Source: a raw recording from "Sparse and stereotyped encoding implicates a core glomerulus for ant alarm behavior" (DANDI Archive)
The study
The authors image odour-evoked calcium signals in the antennal lobe, the brain's first smell centre, of living clonal raider ants (Ooceraea biroi), and ask how alarm pheromones are represented across glomeruli and how alike this is between individuals.

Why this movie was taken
It is one of many recordings with alarm pheromones, general odorants or the negative control; here paraffin oil alone, given from 2.3 to 7.3 s. The ant is a worker 98-104 days into adulthood, with GCaMP6s (brighter when calcium rises) in olfactory sensory neurons, whose axons end in the glomeruli. Two-photon imaging of the right antennal lobe; up is lateral, right is anterior, but the picture may be rotated or mirrored. Left: fluorescence, dim planes brightened up to 5-fold. Right: rise over the first two volumes, black 0% or less to white +150%; falls are not shown, and movement or depth drift can cause speckle, patches or bright edges. Each frame is a maximum projection of 8 of 33 planes (35-140 µm deep, 15 µm apart), so depth is lost. Sideways shifts were cancelled per plane; bleaching was not corrected. 40 frames, about 1.2 s apart, 0 to 47.18 s; 0.385 µm per pixel.

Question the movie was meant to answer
Does the calcium signal in the antennal lobe change when paraffin oil alone is given, and if so, where and when?

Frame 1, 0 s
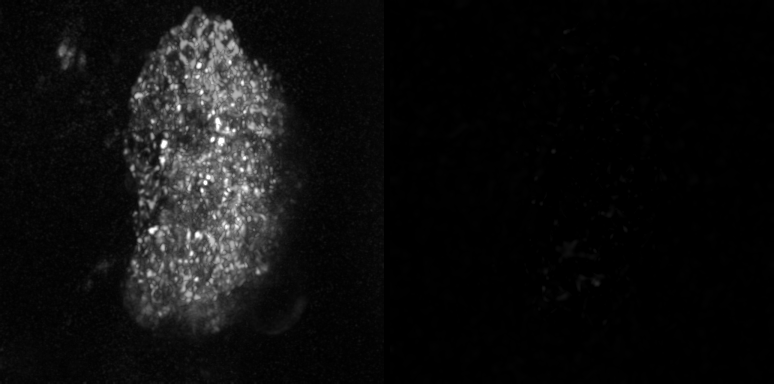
The antennal lobe is at rest, its sensory axon terminals holding baseline calcium before any stimulus arrives. In insects generally, each olfactory sensory neuron in the antenna expresses mainly one odorant receptor, and neurons sharing a receptor converge on the same glomerulus. Odour binding depolarises them, spikes invade their terminals, and calcium enters to release transmitter onto projection neurons and local interneurons. Clonal raider ants have about 500 glomeruli. Because GCaMP6s sits in the sensory neurons, the signal here reports this input, not the lobe's output.

The terminals fill an elongated, densely packed neuropil with bright puncta, probably axon bundles and varicosities, separated by darker gaps. Collapsing several depths overlays glomeruli, so individual borders are hard to trace. Resting brightness reflects sensor amount as well as calcium, so brighter spots are not necessarily more active.

The change map is nearly empty, as it must be when this volume helps set its own baseline. Faint specks and a weak patch toward one end of the lobe could be spontaneous activity, noise or slight movement.

Paraffin oil, a barely volatile solvent, will test whether delivery itself, through airflow, touch or trace contaminants, excites these neurons without added odorant.

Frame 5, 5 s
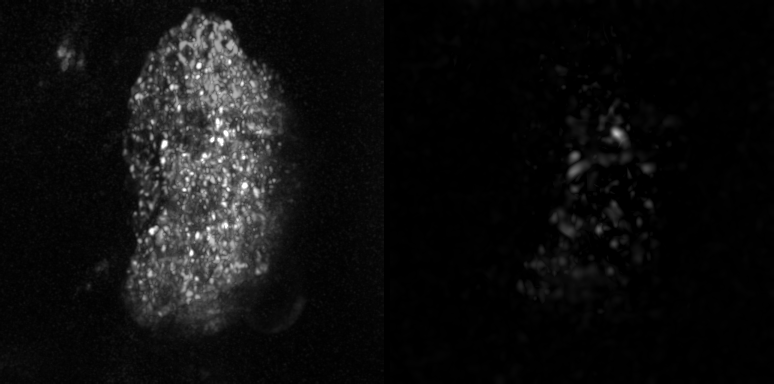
Part of the sensory input appears to change as paraffin oil delivery begins. The lobe was quiet at 0 and 1 s, although those two volumes also set the baseline. In the volume that begins at about 2.4 s, just after onset, scattered rises appear across its middle and toward one end. One compact spot in the central lobe, about 4 by 3 µm, leads and stays brightest, near +100% by 4 to 5 s. A neighbouring elongated pair strengthens more gradually, while the opposite end stays nearly unchanged.

If this is calcium, particular receptor classes are firing and loading their terminals, perhaps because airflow, humidity or trace volatiles excite them; clean air alone activates honey bee glomeruli (PMC8691435). The leading spot is smaller than a glomerulus, so it would be a varicosity or small axon bundle.

Movement is a serious alternative: the resting puncta also rearrange from 2 s, including around the leading spot, as a depth shift would cause. An ant flinching at the air pulse would share this timing. In an alarm-pheromone trial of this ant, speckled rises likewise step up at 2.4 s, whereas its strongest compact responses build only from about 6 s. The persistent compact spots are the better candidates for calcium; the fine scatter probably is not.

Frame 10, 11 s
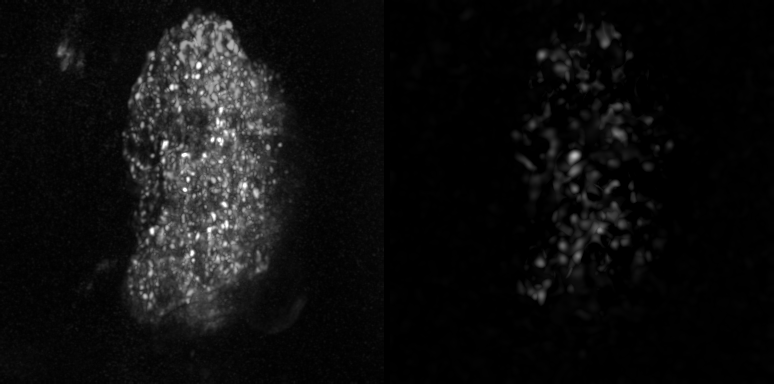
The sensory terminals show no clean shut-off when delivery ends. The rises thin out at 6 s while oil is still flowing, then spread across the lobe in the volume starting at about 7.3 s, including the end that had been nearly unchanged. Most persist to 11 s.

Persistence alone does not exclude calcium, because this ant's strong responses to an alarm pheromone in another trial outlast the stimulus by many seconds. The fine grain and the breadth of the change fit better with the brain settling at a slightly different depth, perhaps as the ant reacts to the airflow switching off; the resting puncta rearrange too. Firing triggered by stimulus offset remains possible, but would have to involve many receptor classes at once.

The elongated pair weakens my earlier reading of a gradual build-up: it nearly loses one member at 6 s, then becomes brightest at 8 s, after the oil has stopped. The central spot that led early behaves differently. It fades smoothly from almost +100% at 5 s to a little under +60% at 11 s, without following the dip at 6 s or the spread at 7 to 8 s, so it remains the better, though unproven, candidate for stimulus-linked calcium.

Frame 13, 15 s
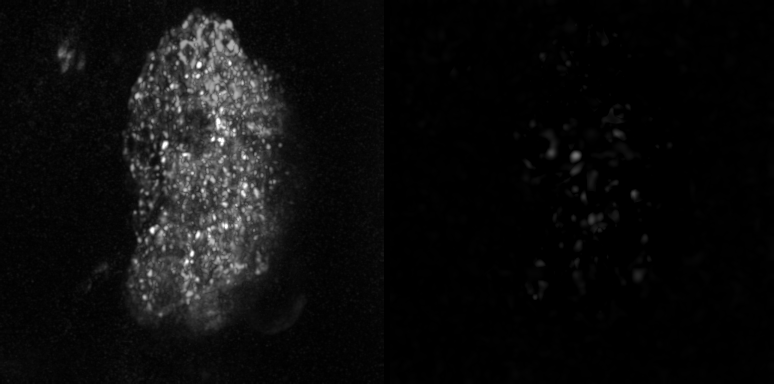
The sensory input map is returning toward its starting state. Rises across the lobe fade through 12 and 13 s, and by 15 s one end of the lobe is almost empty, leaving sparse spots mainly in the central region.

Falling calcium in the terminals, as pumps and exchangers clear it, could produce such a decline, and a slow sensory response could still be ending at this time. Yet the resting puncta also continue to rearrange, some central ones dimming while others nearby brighten, and the overall pattern comes to resemble the first volumes more closely than at 11 s. I therefore favour the brain drifting back toward its original depth, with bleaching perhaps adding to the fade.

The rounder member of the elongated pair, now a persistent central spot, outlasts most others but dims too, along with its elongated neighbour. The separate spot that led at oil onset keeps fading, to about +30%. A small spot farther across the lobe holds up through 15 s. Such unequal decay could reflect prolonged firing in a few axons, but a lasting offset in depth would also leave isolated residues.

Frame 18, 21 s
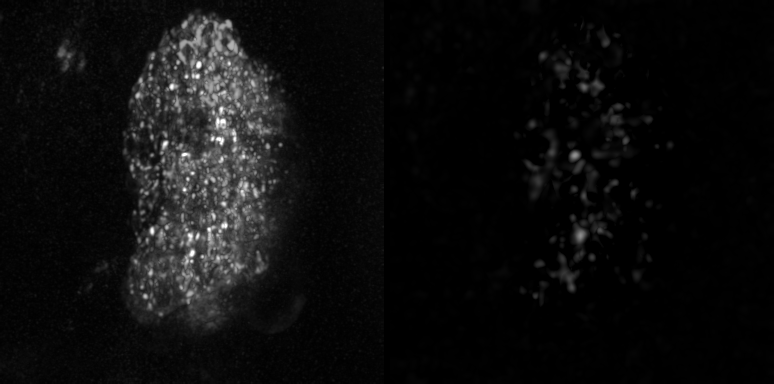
The sensory input map brightens again with no oil flowing, so these rises do not need the stimulus. They are sparsest at about 16 s, return from 17 s and are widespread by 19 to 21 s, more than 10 s after delivery ended. The end of the lobe that was almost empty at 15 s gains several spots by 21 s.

Many of the same structures come back together, including the persistent central spot and its elongated neighbour, while the spot farther across the lobe does the reverse, strongest at 16 s and then dimming. Together with the rearranging resting puncta, this favours slow brain movement, perhaps from haemolymph pumping or muscle tension, carrying terminals in and out of the imaged planes. Spontaneous firing in some receptor classes could contribute, especially in a spot toward the other end that grows steadily from about 16 s.

The separate spot that led at oil onset does not come back with the rest but keeps fading, to about +20%. It therefore stays a candidate for a brief stimulus-linked response, although its resting punctum has also dimmed, as if partly leaving focus. The recovery elsewhere shows that bleaching was not the main cause of the earlier fade.

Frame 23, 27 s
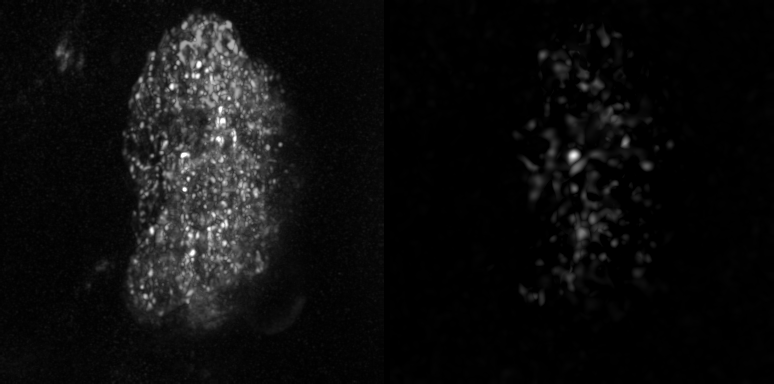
The sensory input map dips and then becomes stronger and more widespread, without any oil. Rises weaken across much of the lobe at 22 to 23 s, return within one volume at 24 s, and persist to 27 s, almost 20 s after delivery ended.

The central compact spot is now at its brightest since 21 s, and a matching punctum brightens in the fluorescence. Spontaneous firing in one receptor class could raise terminal calcium like this, but its recovery alongside many unrelated structures points more to a shared shift in depth. The elongated neighbour and a thin streak beside it instead strengthen at 23 s, while most others are weak, as expected if structures at different depths enter and leave focus in turn. Independent activity is not excluded.

The spot I suggested was growing spontaneously toward the other end fades by 23 s and only partly recovers with the rest, so its steady growth did not last and that reading is weaker.

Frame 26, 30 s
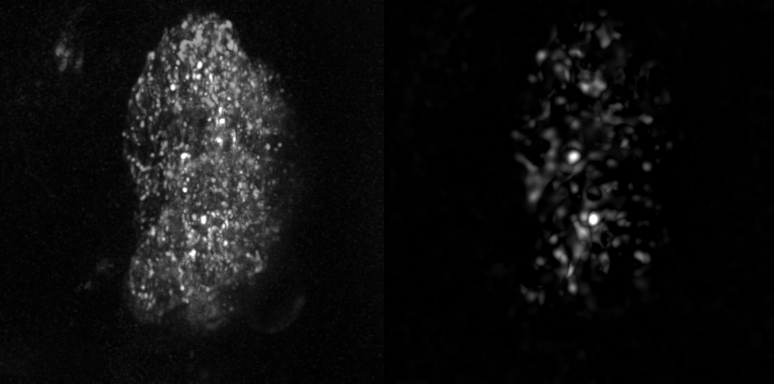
The sensory terminals gain a second strong focal rise, more than 20 s after the oil stopped. It appears at 28 s, farther along the lobe from the persistent central spot, intensifies by 29 s and holds at 30 s. A matching punctum emerges in the fluorescence where none stood out at 27 s.

The order of events matters. The spot more than doubles its rise within the single volume at 28 s, while most of the lobe hardly changes; the general strengthening, with several resting puncta dimming or disappearing, comes at 29 to 30 s. A spontaneous burst in a few axons could load terminals this quickly without disturbing their neighbours, and sustained firing could hold calcium high. The spot is compact, only about 6 by 4 µm, so it would be a varicosity or small axon bundle rather than a whole glomerulus driven by its receptor class. Such a structure could also lie hidden between planes 15 µm apart until the brain shifts slightly.

The later, shared strengthening is probably a further depth shift; for this spot, spontaneous firing and movement are both open. The central spot stays bright throughout, so its late strength still cannot be attributed to oil.

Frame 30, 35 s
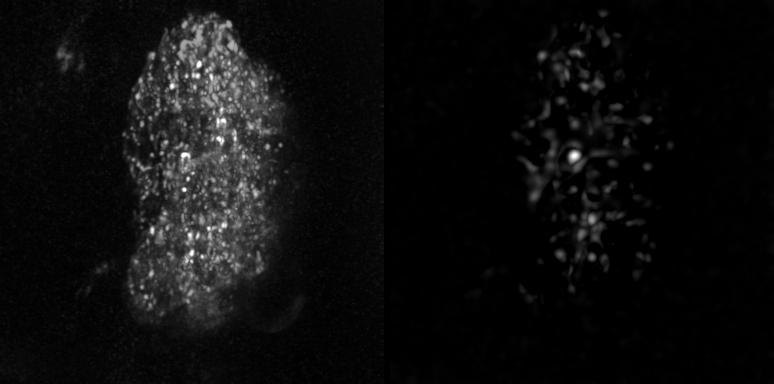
The sensory input map flickers and then thins out, about 25 s after any oil. The second focal spot drops at 31 s to about two thirds of its height, returns at 33 s, then weakens through 34 to 35 s, when its fluorescence punctum has dimmed but not vanished. Rises over much of the lobe follow the same sequence, and a cluster toward one end flares only at 33 s.

Calcium in many unrelated axons could pulse together, but small depth movements of the brain explain the shared rhythm better, and they probably cut the dip at 31 s into the second spot's signal. Beneath that flicker the spot is declining over several seconds, a pace that suits calcium clearing after a burst; it never falls back to its level of 27 s. Sustained or repeated firing there therefore remains possible.

The central spot stays bright throughout, although saturation at +150% could hide modest changes. It may be a structure extended in depth, or axons with lasting raised calcium; neither ties it to the oil.

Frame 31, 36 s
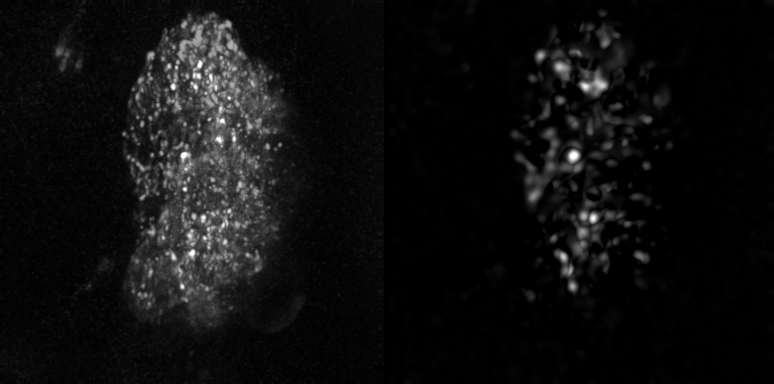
The sensory input map brightens again within one volume, almost 29 s after the oil stopped. Rises strengthen from one end of the lobe to the other, while a thin streak beside the persistent central spot breaks up and weakens. A pair of spots farther along the lobe also intensifies, one of them the second focal spot that had faded by 35 s.

A lobed patch toward the opposite end, roughly 10 µm across and broader than the usual puncta, returns strongly. It had already flared at 29 and 33 s and sunk between. It could be part of a glomerulus whose receptor neurons fired spontaneously, and GCaMP6s can rise this fast. Yet it has come and gone each time with many scattered structures, and several resting puncta change shape or disappear, so another small depth shift remains the likelier cause.

A new elongated spot also emerges near the lobe's centre, rising from about +10% to almost +40% in this volume. Whether it and the patch later change alone or with the rest will help separate calcium from movement.

The central spot stays bright, again without any link to the oil.

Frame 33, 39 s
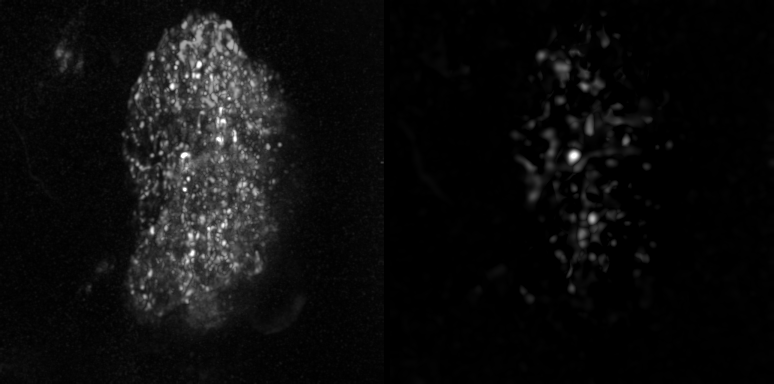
The sensory input map holds through 38 s and then thins sharply within one volume, more than 30 s after the oil stopped. The lobed patch gives the test I proposed: it halves together with the rest by 39 s. Receptor neurons firing on their own schedule need not have matched that timing, and so large a loss in about a second is fast for GCaMP6s, so the glomerular reading is weaker.

The new elongated spot near the lobe's centre does the opposite. It keeps growing, from about +40% at 36 to 38 s to more than +50% at 39 s, while most other rises fall. That independence makes spontaneous calcium in a few axons more plausible here than for the patch, although one structure moving into focus could also do this.

A thin process running from beside the central spot likewise becomes a clearer line as its neighbours fade, much as the streak there did at 23 s. This is probably an axon bundle at another depth moving into focus. A faint fibre outside the lobe also emerges, and the lobe's own puncta rearrange into a pattern close to that of 35 s, again favouring brain movement over a lobe-wide fall in calcium.

The central spot stays strong, so persistently raised calcium there remains possible, but still with no link to the oil.

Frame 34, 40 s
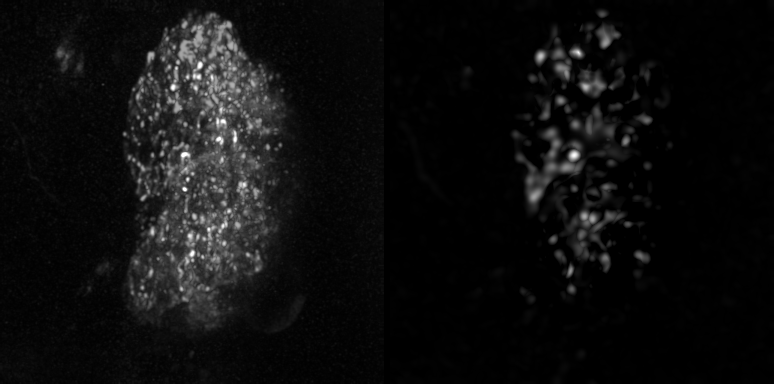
The sensory input map rebounds within one volume, about 33 s after the oil stopped, and much of it returns to the arrangement described at 36 s. The process beside the central spot breaks up and weakens again, while the single bright spot farther along the lobe becomes a close pair.

Receptor neurons firing independently would be unlikely to restore such a combination of gains and losses. A brain moving back to an earlier depth would do so readily, so the lobe is probably shifting between a few positions, perhaps with muscle contraction or haemolymph pumping.

The broad rise along one margin near the central spot strengthens and partly merges with its neighbours. Spontaneous calcium in several axons there is possible, but the puncta along that margin also rearrange. The central spot stays bright but looks slightly narrower with a dark rim, suggesting that even this structure is not stationary in the imaged planes.

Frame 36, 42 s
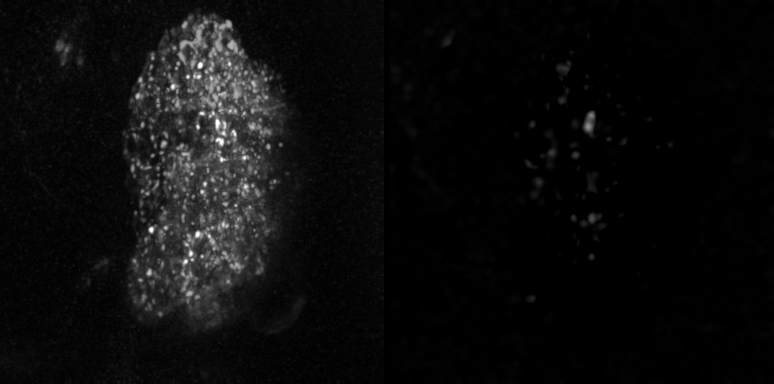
The sensory input map collapses between 41 and 42 s, about 35 s after the oil stopped. At 41 s most rises, including the central spot, are still strong; one volume later only faint residues remain across the lobe.

The central spot's loss is the telling change. It falls from one of the brightest structures, above +100%, to a weak remnant in about a second, its bright punctum disappears from the fluorescence, and the resting puncta rearrange more than in any other single step. A synchronous end to firing would normally leave a slower GCaMP6s decay, so the brain has more likely jumped back toward its initial depth. My suggestion that axons there held lasting raised calcium now looks unlikely. The return is only partial: the puncta match the start about as well as they did at 11 s, when rises were still widespread. The lobe has meanwhile dimmed by about a quarter, through bleaching or lost focus, and because falls are not shown this makes the map look emptier than the terminals' real state.

The elongated spot near the lobe's centre does the opposite, strengthening at 41 s and becoming the most prominent rise at 42 s. It has grown almost steadily since 36 s through the shared dips and recoveries, so spontaneous calcium in a few axons is plausible, but one structure remaining out of register with its baseline would look similar.

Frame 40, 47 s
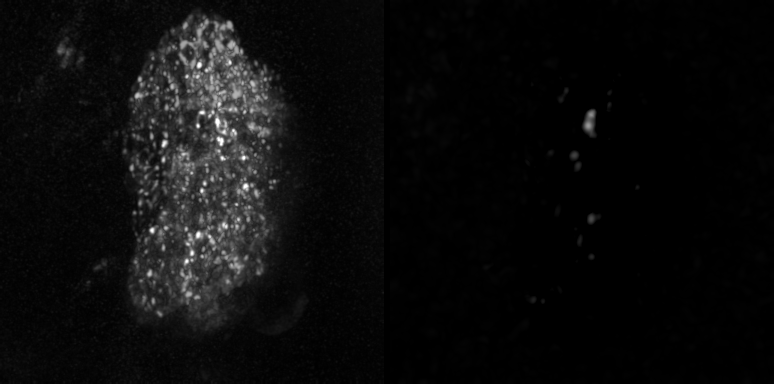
The sensory input map ends nearly empty, about 40 s after the oil stopped. By 44 s only a few rises remain. Two neighbouring puncta in mid-lobe brighten in the fluorescence at 44 to 46 s without a matching rise, because they were about this bright in the baseline volumes too; this supports a brain nearer its initial depth. At 47 s they dim and small rises reappear nearby, one at the site of the persistent central spot, suggesting a slight shift away. The return is incomplete, since other puncta differ from the start, and a lobe about a quarter dimmer than at 0 s, with its falls hidden, could conceal modest calcium rises.

The elongated spot, about 10 µm long, persists and grows slightly while its surroundings stay quiet, and the curved structure beneath it brightens too. Spontaneous firing in a few axons sharing a glomerulus is therefore more plausible here than for most earlier spots, although a local tilt or distortion could look similar. A small residue also remains where the second focal spot appeared at 28 s. Neither has timing that links it to the oil.

Overall, no convincing oil-evoked calcium response stands out. The compact spot that led at onset and faded smoothly over the next 15 to 20 s is the only candidate, and a small response could be hidden by the movement.

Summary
Odour receptor neurons in the antenna send axons to the antennal lobe, where spikes raise calcium in their terminals. GCaMP6s reports this sensory input, not the lobe's output. The terminals began quiet at 0 to 1 s, the volumes that set the baseline. Scattered rises appeared from about 2.4 s, near oil onset, spread at about 7.3 s as delivery ended, and thinned by 15 to 16 s. They returned without oil at 17 to 21 s and were strong at 30 s, when two compact spots stood out. They flickered until 41 s, then collapsed at 42 s. By 47 s few remained. The resting puncta had then come only part of the way back to their pattern at 0 s, in a lobe about a quarter dimmer.

Many unrelated structures changed together, often within one volume, while puncta rearranged and then partly returned. This points mainly to the brain shifting between depths, probably through muscle or haemolymph movement. A few spots kept their own time: one that led at oil onset and faded smoothly, one that jumped up at 28 s, and an elongated one that grew from 36 s. Calcium in a few axons may contribute there.

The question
The movie answers this partly. The measured signal changes during oil, from about 2.4 s, mainly in the middle of the lobe and toward one end, but I see no convincing oil-evoked calcium response. Stronger rises came at 24 to 41 s without oil, shared by many structures whose puncta rearranged, which favours movement. The best candidate is the compact central spot, about 4 by 3 µm, that led at onset: it reached about +100% at 4 to 5 s, faded to about +30% by 15 s, and did not return with the later waves. It is a different structure from the persistent central spot that was bright at 30 and 39 s and nearly vanished at 42 s. Puncta around it rearranged as it appeared, and in an alarm-pheromone trial of this ant a speckled step also came at 2.4 s, while the strongest compact responses built from about 6 s. The candidate could therefore be a response to the airflow or a depth shift. A small response, or any fall in calcium, could be hidden, and one trial cannot show whether the timing at onset was chance.

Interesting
1. An elongated central spot, about 10 µm long, emerges at 36 s, grows almost steadily through the shared dip at 39 s and the collapse at 42 s, and is still bright at 47 s in a quiet lobe. It could be spontaneous firing of axons sharing a glomerulus. Confidence is low to moderate, because local distortion could mimic it. Finer depth sampling with a calcium-insensitive marker, and recording before and after antennal nerve block, would test this.

2. The lobe seems to leave and regain similar positions: its puncta at 39 s match those at 35 s better than those at 38 s, and at 42 s they jump part of the way back toward the start. Muscle contraction or haemolymph pumping could do this. Confidence is moderate to high for movement and low for its cause. Filming the antennae and mouthparts during imaging, with and without muscle block, would help.

3. A faint fibre outside the lobe emerges at 39 s, is clearest at 40 s and is gone by 44 s, so it probably crossed the imaged planes as the brain moved. It could be a stray sensory axon, or an autofluorescent trachea or nerve sheath. Confidence in its identity is very low. Anti-GFP staining and imaging of ants without GCaMP would distinguish them.

